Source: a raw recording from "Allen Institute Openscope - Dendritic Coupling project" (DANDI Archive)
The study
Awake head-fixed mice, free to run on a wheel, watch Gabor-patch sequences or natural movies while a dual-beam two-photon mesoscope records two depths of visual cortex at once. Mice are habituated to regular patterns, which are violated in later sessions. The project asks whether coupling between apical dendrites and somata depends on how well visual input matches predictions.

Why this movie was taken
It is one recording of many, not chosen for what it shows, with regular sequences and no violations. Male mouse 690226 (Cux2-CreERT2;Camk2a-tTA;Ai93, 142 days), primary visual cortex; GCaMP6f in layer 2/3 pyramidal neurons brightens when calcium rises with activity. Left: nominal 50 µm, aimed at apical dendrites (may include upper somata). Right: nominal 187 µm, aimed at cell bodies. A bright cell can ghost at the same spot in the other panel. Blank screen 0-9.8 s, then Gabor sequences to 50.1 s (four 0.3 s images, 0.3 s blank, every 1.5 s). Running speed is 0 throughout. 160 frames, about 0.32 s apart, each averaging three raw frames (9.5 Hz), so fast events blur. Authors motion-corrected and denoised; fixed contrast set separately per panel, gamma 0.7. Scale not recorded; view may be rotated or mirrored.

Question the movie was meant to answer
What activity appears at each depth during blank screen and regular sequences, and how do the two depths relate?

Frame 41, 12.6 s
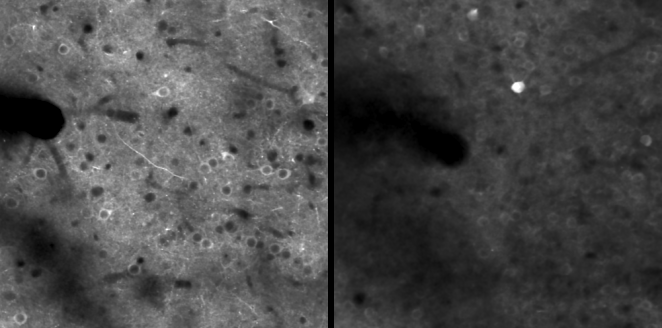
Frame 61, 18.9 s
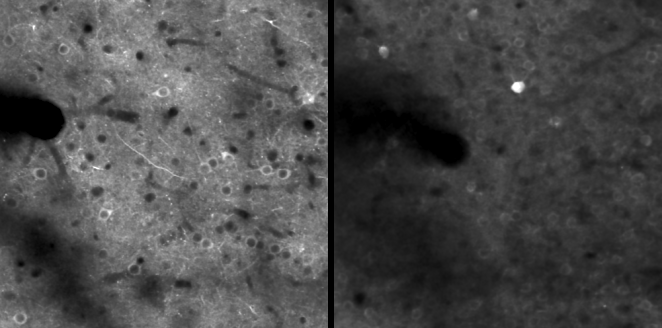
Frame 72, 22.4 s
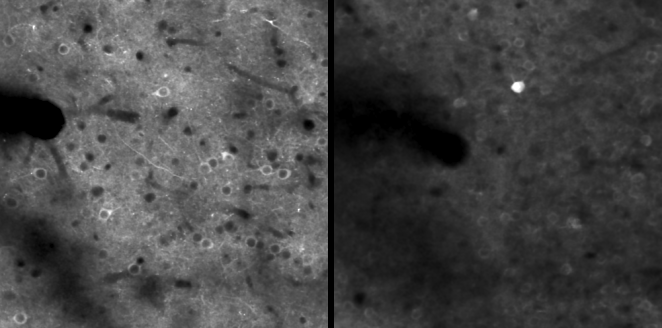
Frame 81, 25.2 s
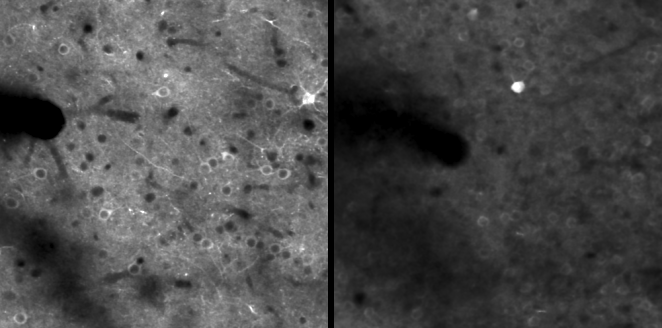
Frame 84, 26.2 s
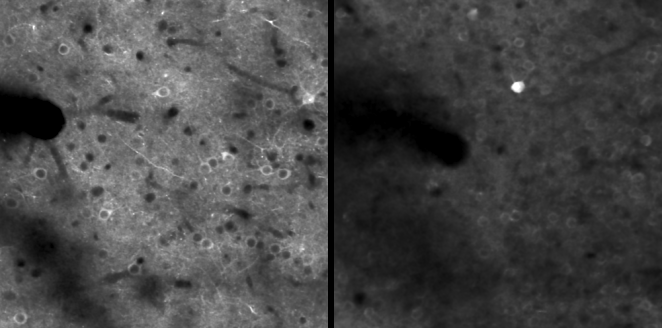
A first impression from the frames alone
Tuft rises bunch near sequence onset, some too early to be a response to the first image. The summary says the tuft has no preferred phase, but it mixes rise times and peak times. Taking onsets as 9.8 s + 1.5 s x n, the first visible rises in the notes are about 12.6-12.9, 13.6, 15.8, 17.3, 19.5, 26.5, 35.3, 40.3, 42.9, 44.4 and 47.3 s. Roughly seven or eight of these eleven begin within about one frame of an onset (12.8, 15.8, 17.3, 26.3, 35.3, 42.8, 44.3, 47.3 s). The other three begin 0.5-0.8 s into a sequence, and almost none begin in the last third of the cycle. The 12.6 and 47.3 s rises leave little or no time for visual latency. Inference: an apical compartment may be timed by the expected restart of the sequence, or by a late blank/offset response, as a temporal prediction would be. This is a post hoc reading with 0.3 s averaging, and the tuft also fires spontaneously.

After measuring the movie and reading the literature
Dendrite's sequence-start timing is not shown to anticipate
In one mouse, a nerve cell's upper dendrites brightened near the start of an image sequence in 8 of 11 cases, but none was shown to begin early, 17 of 27 sequences drew no new event, and the bunching was not seen in what looks like the same dendrite filmed 17 days before.

The tests that this claim needs could not be run: onsets at the raw 9.5 Hz against logged stimulus times over the whole session, and sequences that are delayed or omitted. The one repeat that could be tested came out against it.

The cell is one superficial pyramidal tuft, one mouse, one 50 s clip. Its scattered pieces flash together (r = 0.87-0.98), both on the blank screen (3 large events) and during Gabor sequences.

The first reader's count is right: 8 of 11 rises lie within one frame of a sequence start, and 3 of 11 at 0.54-0.75 s. A small rise at the first sequence makes it 9 of 12. But the evidence is marginal: p = 0.033 for the stated window, 0.10-0.14 for any window of that width, Rayleigh p = 0.018-0.116 depending on which rises are counted, and 5 of 9 at a stricter threshold. Only 10 of 27 sequences contain one of the 11 rises. In a movie without Gabors, 2 of 7 ROIs with few events reached comparable phase concentration by chance.

The claim that some rises are too early for vision is not supported. Frame labels mark the start of 0.32 s averages, so three bins begin 0.00-0.04 s before an onset while mostly covering time after it. Fitted onsets for the 8 bunched events are best at 0.03-0.21 s after the first image. None requires a pre-onset start, though two allow zero latency. Averaging can produce the apparent earliness: simulated first bins start on average 0.085 s before the true onset. The excerpt's few events could produce the bunching by chance. The denoiser's effect is unknown.

A dendrite of matching shape was filmed 17 days earlier. Depending on the rule, 0 of 5 to 1 of 7 of its rises are near onset; most fall late in the sequence, and pooled sessions show no preferred phase (p = 0.37-0.78). This is weak: events are few, the mouse ran, and image positions were redrawn per session in the predecessor project, so a visually driven cell may shift. A tuft timed by the restart would be expected not to shift (inference). Strongly locked ROIs elsewhere (R up to 0.93) show the measure works.

Seen: intermittent whole-tuft events, marginally bunched in one clip. Untested: their cause. I favour spontaneous events and ordinary unreliable visual responses; an offset response cannot be separated. The nearest paper opened, PMC10849505, already describes anticipatory-looking activity before sequences that does not depend on training. No general statement about apical dendrites follows.

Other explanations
(1) Anticipation of the restart, about 5%. For: three bins start 0.00-0.04 s before onset, and 2 of 8 fitted ranges include zero. Against: 0 of 8 requires a pre-onset start; the matching tuft is not bunched 17 days earlier.

(2) Response to the previous image's offset or to the blank, at about 0.3-0.5 s latency, about 8%. It fits the phase and cannot be separated in a strictly periodic clip.

(3) Averaging, and perhaps the denoiser, make rises look early. Labels are bin starts; in simulation the first bright bin starts 0.085 s before the true onset on average (5-95%: -0.23 to +0.06). Small feet precede blank events too (6-12% of peak versus up to 13%). This explains the apparent earliness, not the bunching. The denoiser's temporal window is undocumented here.

(4) Panel-wide artefact: mainly separate thin pieces brighten, but shallow panel-mean power at 0.667 Hz is 2.2 times the median (16% of frequencies as high), so a weak global component is not ruled out.

(5) Deep-soma bleed: top deep-plane correlations lie at tuft coordinates, as ghosts would; no separate deep soma appeared among six top hits.

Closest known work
Nearest: PMC10849505 (opened in passages). V1 L2/3 imaging with four-image sequences and 800 ms gray; cells ramping before the next sequence look anticipatory but are present at baseline and unchanged by training. Same: layer and periodic sequences. Differs: visually responsive somatic ROIs, many trials, gratings.

PMC13496207 (passages): ramping before predictable stimuli exists in naive mice and is argued to be relaxation. Differs: not dendrites; audiovisual stimuli.

PMC10860604 (passages): L2/3 and L5 apical dendrites, A-B-C-D-G Gabors; tests violations. Gabor positions redrawn each session.

PMC10192216 (passages): the dataset paper for it.

PMC6974354 (passages): correlated tuft-wide transients in V1 in darkness and stimulation. Differs: layer 5.

What is left as new: only an unproven phase preference in one L2/3 tuft in one 40 s stimulus period.

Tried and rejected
Deconvolved sub-frame timing alone: simulated bias -0.06 to -0.09 s, SD 0.10 s; the sub-frame line in a check chose wrong event groups and is discarded. Single-onset fits assume kernels and a 40-unit noise level, so their ranges are approximate.

Interval shuffle (p = 0.002) favours bunching but I distrust it: most intervals are near half a period, which makes shuffled sets alternate.

Spike-weighted vector strength at 0.667 Hz was unremarkable (0.15; 27% of frequencies as high).

Pooling both sessions: p = 0.37-0.78 under all rules. My first report used only the rule giving 0 of 5 and left out frame 56 of the earlier movie (phase +0.03 s), a bunched and large rise; it is now included.

Automatic ROIs in the main movie: 0 of 4 with at least six rises reached R = 0.49; one of those, a tuft segment, gave R = 0.41 (n = 7). In the earlier movie 3 of 8 did, two on the matching tuft (R = 0.54, 0.59; n = 6), but centred late in the sequence (phases).

